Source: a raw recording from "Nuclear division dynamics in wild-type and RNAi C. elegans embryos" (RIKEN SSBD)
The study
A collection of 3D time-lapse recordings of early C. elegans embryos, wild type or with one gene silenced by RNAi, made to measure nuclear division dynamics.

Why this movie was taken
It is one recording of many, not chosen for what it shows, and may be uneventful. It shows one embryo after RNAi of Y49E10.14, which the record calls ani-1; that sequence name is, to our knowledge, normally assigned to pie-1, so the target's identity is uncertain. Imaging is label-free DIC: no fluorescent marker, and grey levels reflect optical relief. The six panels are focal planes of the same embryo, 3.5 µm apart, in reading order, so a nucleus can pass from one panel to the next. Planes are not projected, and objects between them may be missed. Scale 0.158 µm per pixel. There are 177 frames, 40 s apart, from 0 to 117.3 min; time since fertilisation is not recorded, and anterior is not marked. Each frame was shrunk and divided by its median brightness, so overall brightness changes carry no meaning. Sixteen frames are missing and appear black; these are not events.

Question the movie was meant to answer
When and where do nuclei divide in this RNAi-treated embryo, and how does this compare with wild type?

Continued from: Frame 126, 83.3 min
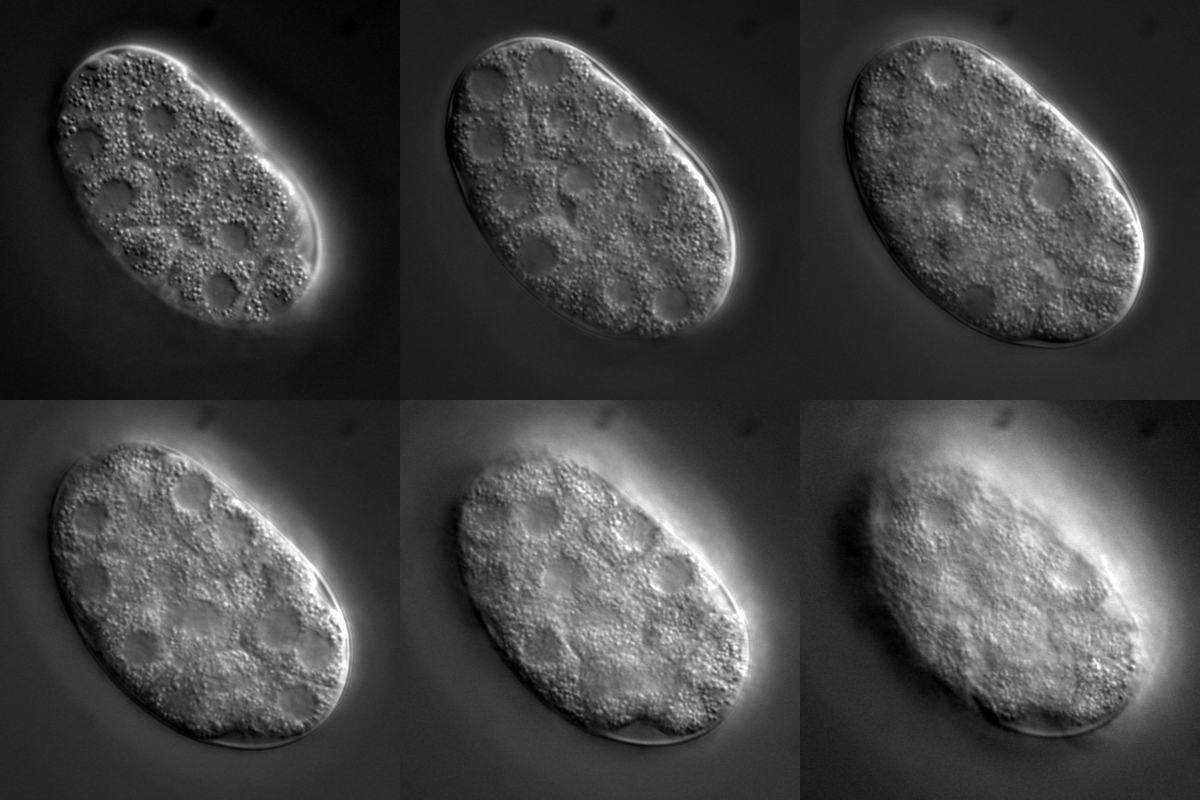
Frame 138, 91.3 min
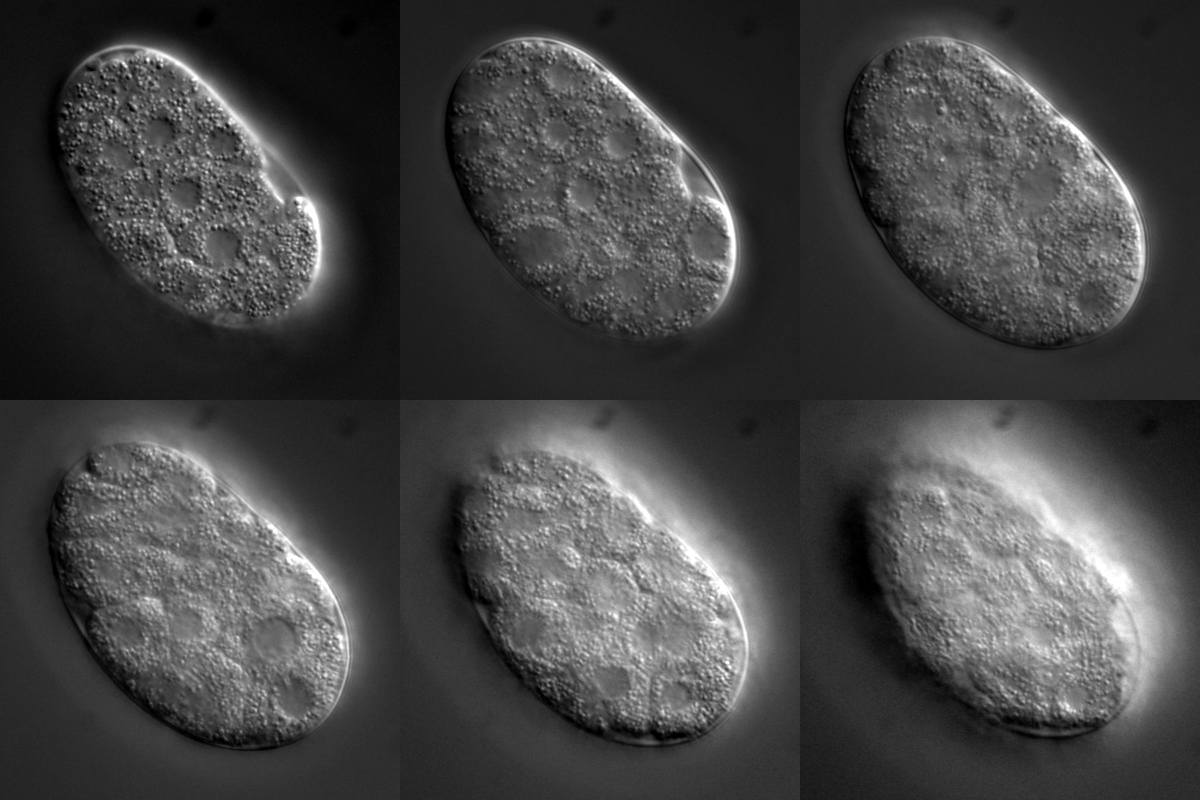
The AB cells are entering their fifth round of mitosis, while the ventral cells rearrange as expected of gastrulation. Most AB nuclei stay crisp through 88.6 min, then blur from about 90.0 min, and many anterior ones have lost their outlines by 91.3 min, leaving granule-poor zones, probably spindles. This entry comes roughly 25 min after the last, so the cycle keeps lengthening as in wild type, with the AB cells still broadly in step.

Ca and Cp probably complete their division: the deep dorsal notch sharpens at 84.6 min and then closes, and round nuclei flank new boundaries there by 88–91 min.

From about 84 min the ventral surface over Ea and Ep pulls away from the shell, the gap deepening by 87–90 min. The cell posterior to them, probably P4, then spreads across it: its nucleus climbs from the fourth plane at 87 min to the second at 90–91 min, about 7 µm, as the cell bulges along the shell and narrows the gap to a cleft. Ep's nucleus is crisp and Ea's is beginning to soften, both inward of the gap. Apical contraction of the E cells, with a neighbour closing over them, is the likeliest explanation, although myosin and membranes are not labelled.

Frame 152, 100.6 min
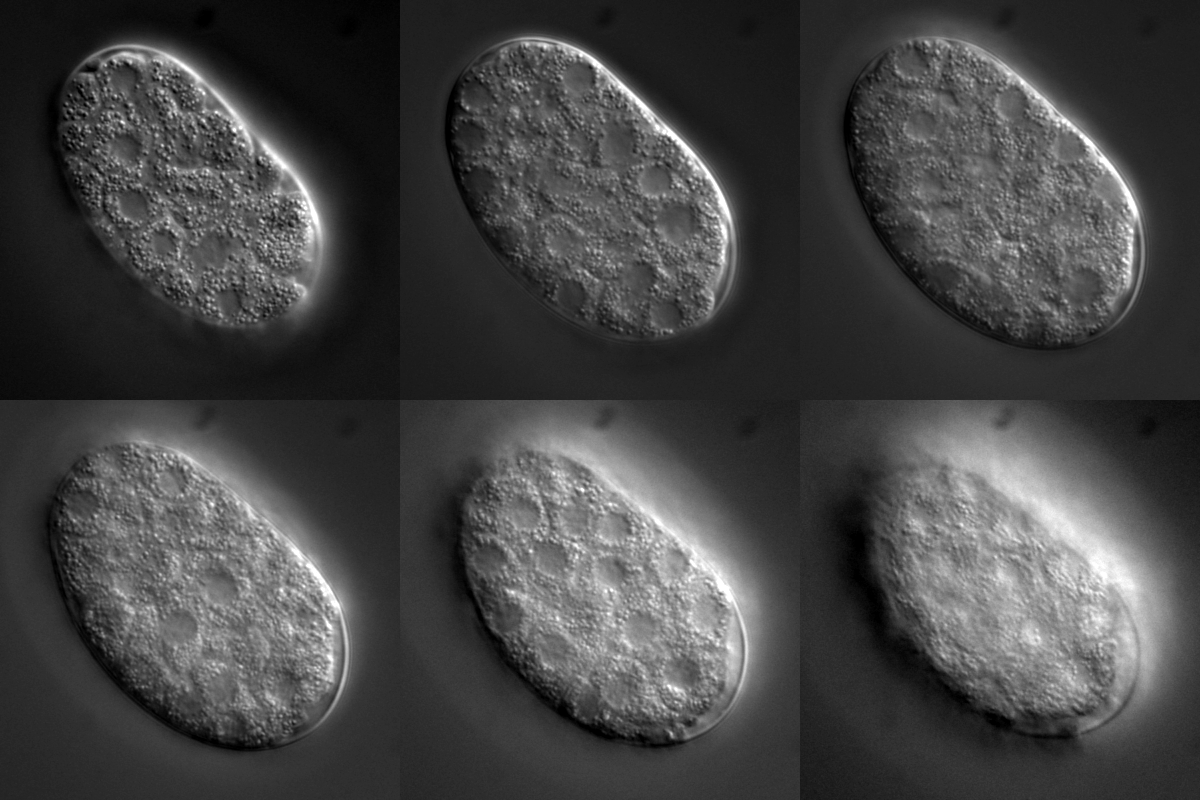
Ea and Ep divide at last, as the ventral surface closes over them and the AB lineage completes its fifth round. Ea's nucleus stretches into a granule-poor zone by 92.0 min and is gone by 93.3 min; Ep's persists to 94.0 min and is gone by about 95 min. That is 37–39 min after E divided and some 17 min after the MS daughters. Wild-type E daughters also take about 40 min, against 22–24 for MS daughters, because P2's signal raises the mitotic inhibitor WEE-1.1 in E (PMC4152275), so E's identity and its long cycle appear intact here.

The gap over these cells narrows to a slit by 94.6 min and has largely closed by 96.0 min as probable P4 and other neighbours spread together, the best evidence here that the E daughters have been covered.

Small, clear AB nuclei re-form from about 94.6 min, and by 100.6 min crisp nuclei crowd most planes, smaller than before because cleavage occurs without growth. Overlap prevents a count of 32 AB cells, but widespread re-formation argues against general mitotic failure. From about 99 min the nuclei of the ventral MS granddaughters blur, so they are probably entering mitosis. Posterior cells retract from the shell in the deeper planes; local rounding or traction could explain this.

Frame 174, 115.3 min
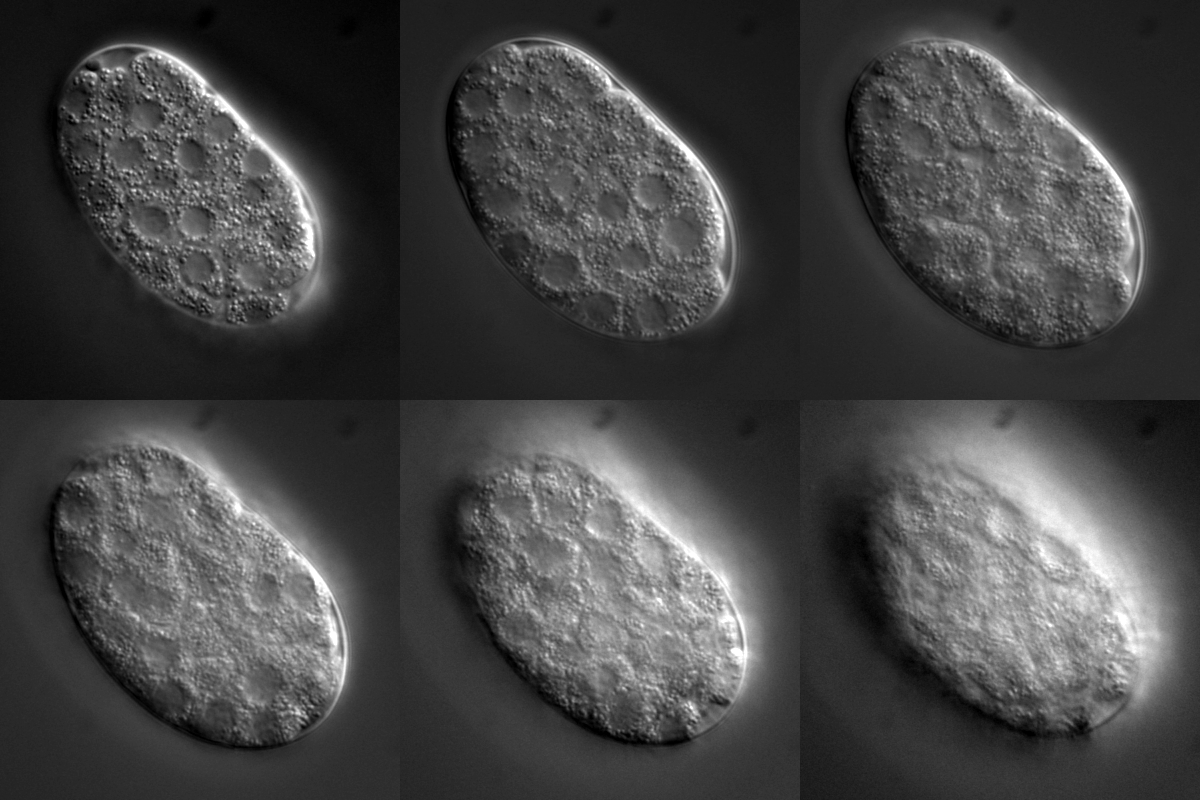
The MS granddaughters divide early in this interval, and the AB-lineage cells then sit in a long interphase. Three of the four large ventral nuclei followed since 83 min lose their outlines between 100 and 103 min, one stretching into a clear zone at 102 min, and small nuclei appear along that flank by 103–105 min. This comes about 26 min after the previous MS division, so that lineage's cycle lengthens too.

Most superficial AB nuclei enlarge and stay crisp through 112.6 min, and those in the upper planes are still intact at 115.3 min, about 24 min after the last mitotic entry. Deeper nuclei look softer at 115.3 min, which could be early mitotic entry or a shift between planes.

Curved boundaries stand out at mid-depth toward the posterior dorsal side from about 110 min, while some nuclei there become indistinct. Descendants of C are likelier to be dividing than E's, which divided only about 20 min ago and belong to a slowly cycling lineage, but I cannot trace them.

A cell bulges from the posterior-ventral surface at 103–112 min, then flattens, and the deep posterior gap has largely closed by 115.3 min. A notch forms in the anterior-ventral flank across several planes; mesoderm cells ingressing there after the endoderm, as in wild type (PMC3583717), could cause it. No general division failure is evident.

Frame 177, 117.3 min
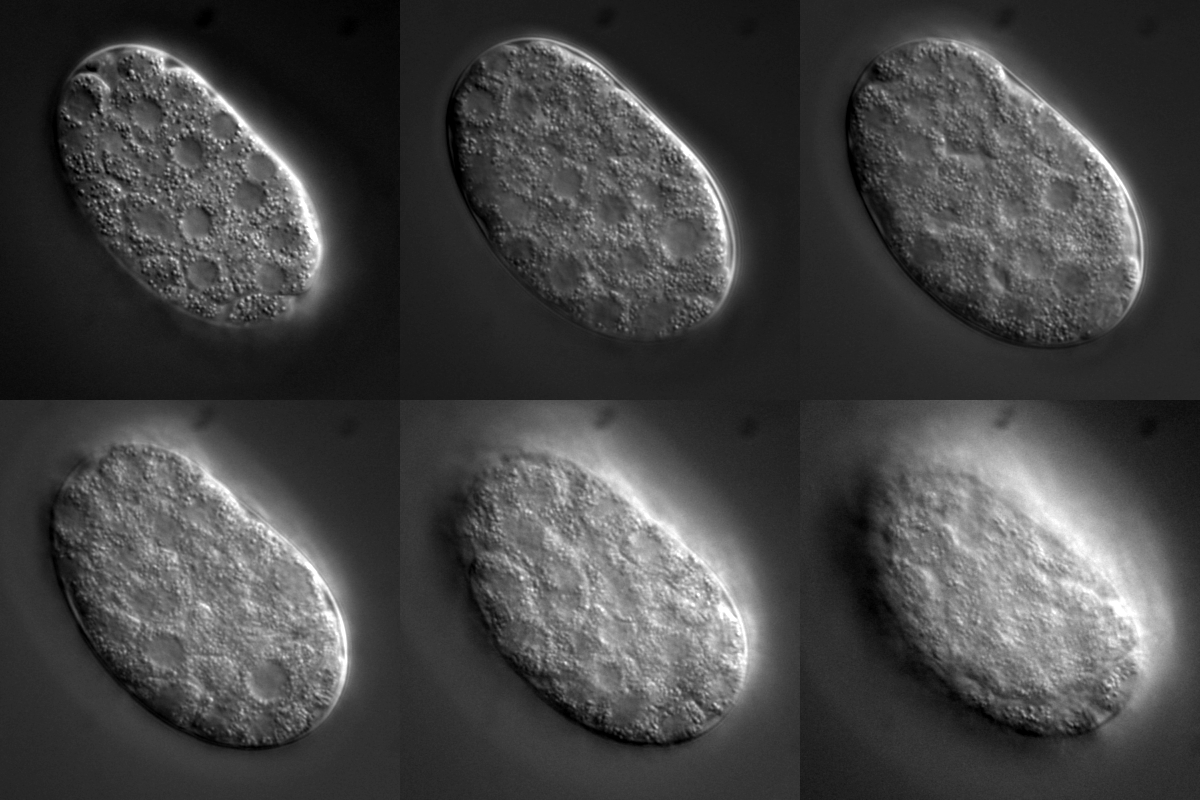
The AB lineage is probably starting its sixth round of mitosis, with deeper anterior cells entering first as the recording ends. Several anterior nuclei in the middle and deep planes lose their outlines between 115.3 and 117.3 min, while most nuclei in the uppermost plane stay intact. Posterior nuclei sharpen in the middle planes, so defocus alone is unlikely to explain the anterior loss. Entry comes about 26 min after the fifth round's, continuing the gradual lengthening seen in wild type.

Round nuclei now lie near the curved mid-depth boundaries, as expected if cells there have just divided. Their posterior-dorsal position suits descendants of C; E's descendants are less likely so soon after their last division. The anterior-ventral notch becomes shallower and the posterior-ventral surface smooths against the shell, consistent with relaxing cortices and spreading contacts.

Through 117 min, the traceable divisions resemble wild type in order and placement. This argues against gross division failure, but cannot identify the target or exclude weak knockdown or later fate defects.

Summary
Early C. elegans cleavage partitions the egg without growth: polarity positions spindles, and inherited regulators give each lineage its own cycle. At 0 min the pronuclei met beside a probable pseudocleavage furrow. By 9.3 min an unequal first division had produced AB and P1. AB divided before P1, giving four cells by 23.3 min. ABa and ABp entered anaphase together near 34 min, with skewed axes. EMS divided at about 38–39 min and P2 at about 41–43 min, giving eight cells by 45 min.

Further AB rounds came near 49, 66 and 91 min. Another, AB's sixth, was probably starting at 117 min, so intervals lengthened from about 13 to 26 min while AB cells stayed broadly in step. MS and E divided at 55–56 min, C by 62 min and P3 near 63 min; MS daughters near 76 min, C daughters near 83 min and MS granddaughters at about 100–103 min. Ea and Ep waited until 92–95 min, moving inward as the ventral surface closed over them, which fits normal gastrulation.

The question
The movie answers this partly. Division times and places are clear through about twelve cells, and the MS, E and P3 divisions can be followed further: the frames at 32.0 and 50.0 min show ABa and ABp, then their four daughters, in mitosis while other lineages keep intact nuclei. By 76.0 min overlapping nuclei prevent full counts, and by 117.3 min only regional mitotic entry is readable. One wild-type N2 recording from the same collection runs almost in step, with AB-lineage divisions near 19, 34, 49, 66 and 91 min, MS and E at 55–57 min, and probable E daughters losing their nuclei at about 91 and 95 min. Order, asymmetry and timing therefore look wild type, with no gross failure seen. However, this is one embryo against one control, temperature is not given, and spindle axes are mostly inferred. Modest timing changes, weak knockdown or later fate defects cannot be excluded.

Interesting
First, the flank indentation at 0 min relaxed as the pronuclei centred, and AB's furrow later closed from one side first. Other work finds that anillin knockdown makes AB's furrow close more evenly (PMC10709429), so both observations argue weakly against severe ANI-1 loss. Confidence is moderate. Sequencing the RNAi clone and measuring tagged ANI-1 and PIE-1 would test the target.

Second, the deep AB daughters lay anterior to their sisters at 37–38 min, by about 2.5 µm in ABa's pair and 5–7 µm in ABp's. This probably reflects chiral actomyosin flow. The skew is fairly certain, its handedness unknown. A known imaging direction and labelled myosin would settle it.

Third, sister lineages separated sharply in timing: the MS daughters divided about 20 min after MS, but Ea and Ep took 37–39 min. Wild type shows the same split, produced by P2's signal to E (PMC4152275), so that signal probably worked. Meanwhile the surface over Ea and Ep withdrew from about 84 min, and a neighbour, probably P4, spread across it by 96 min. An earlier dent, at 68–77 min, lay over MSp instead and is unexplained. Confidence is fairly high for the timing and moderate for the covering. Labelled membranes and myosin, an E-lineage reporter and finer depth sampling would test both.

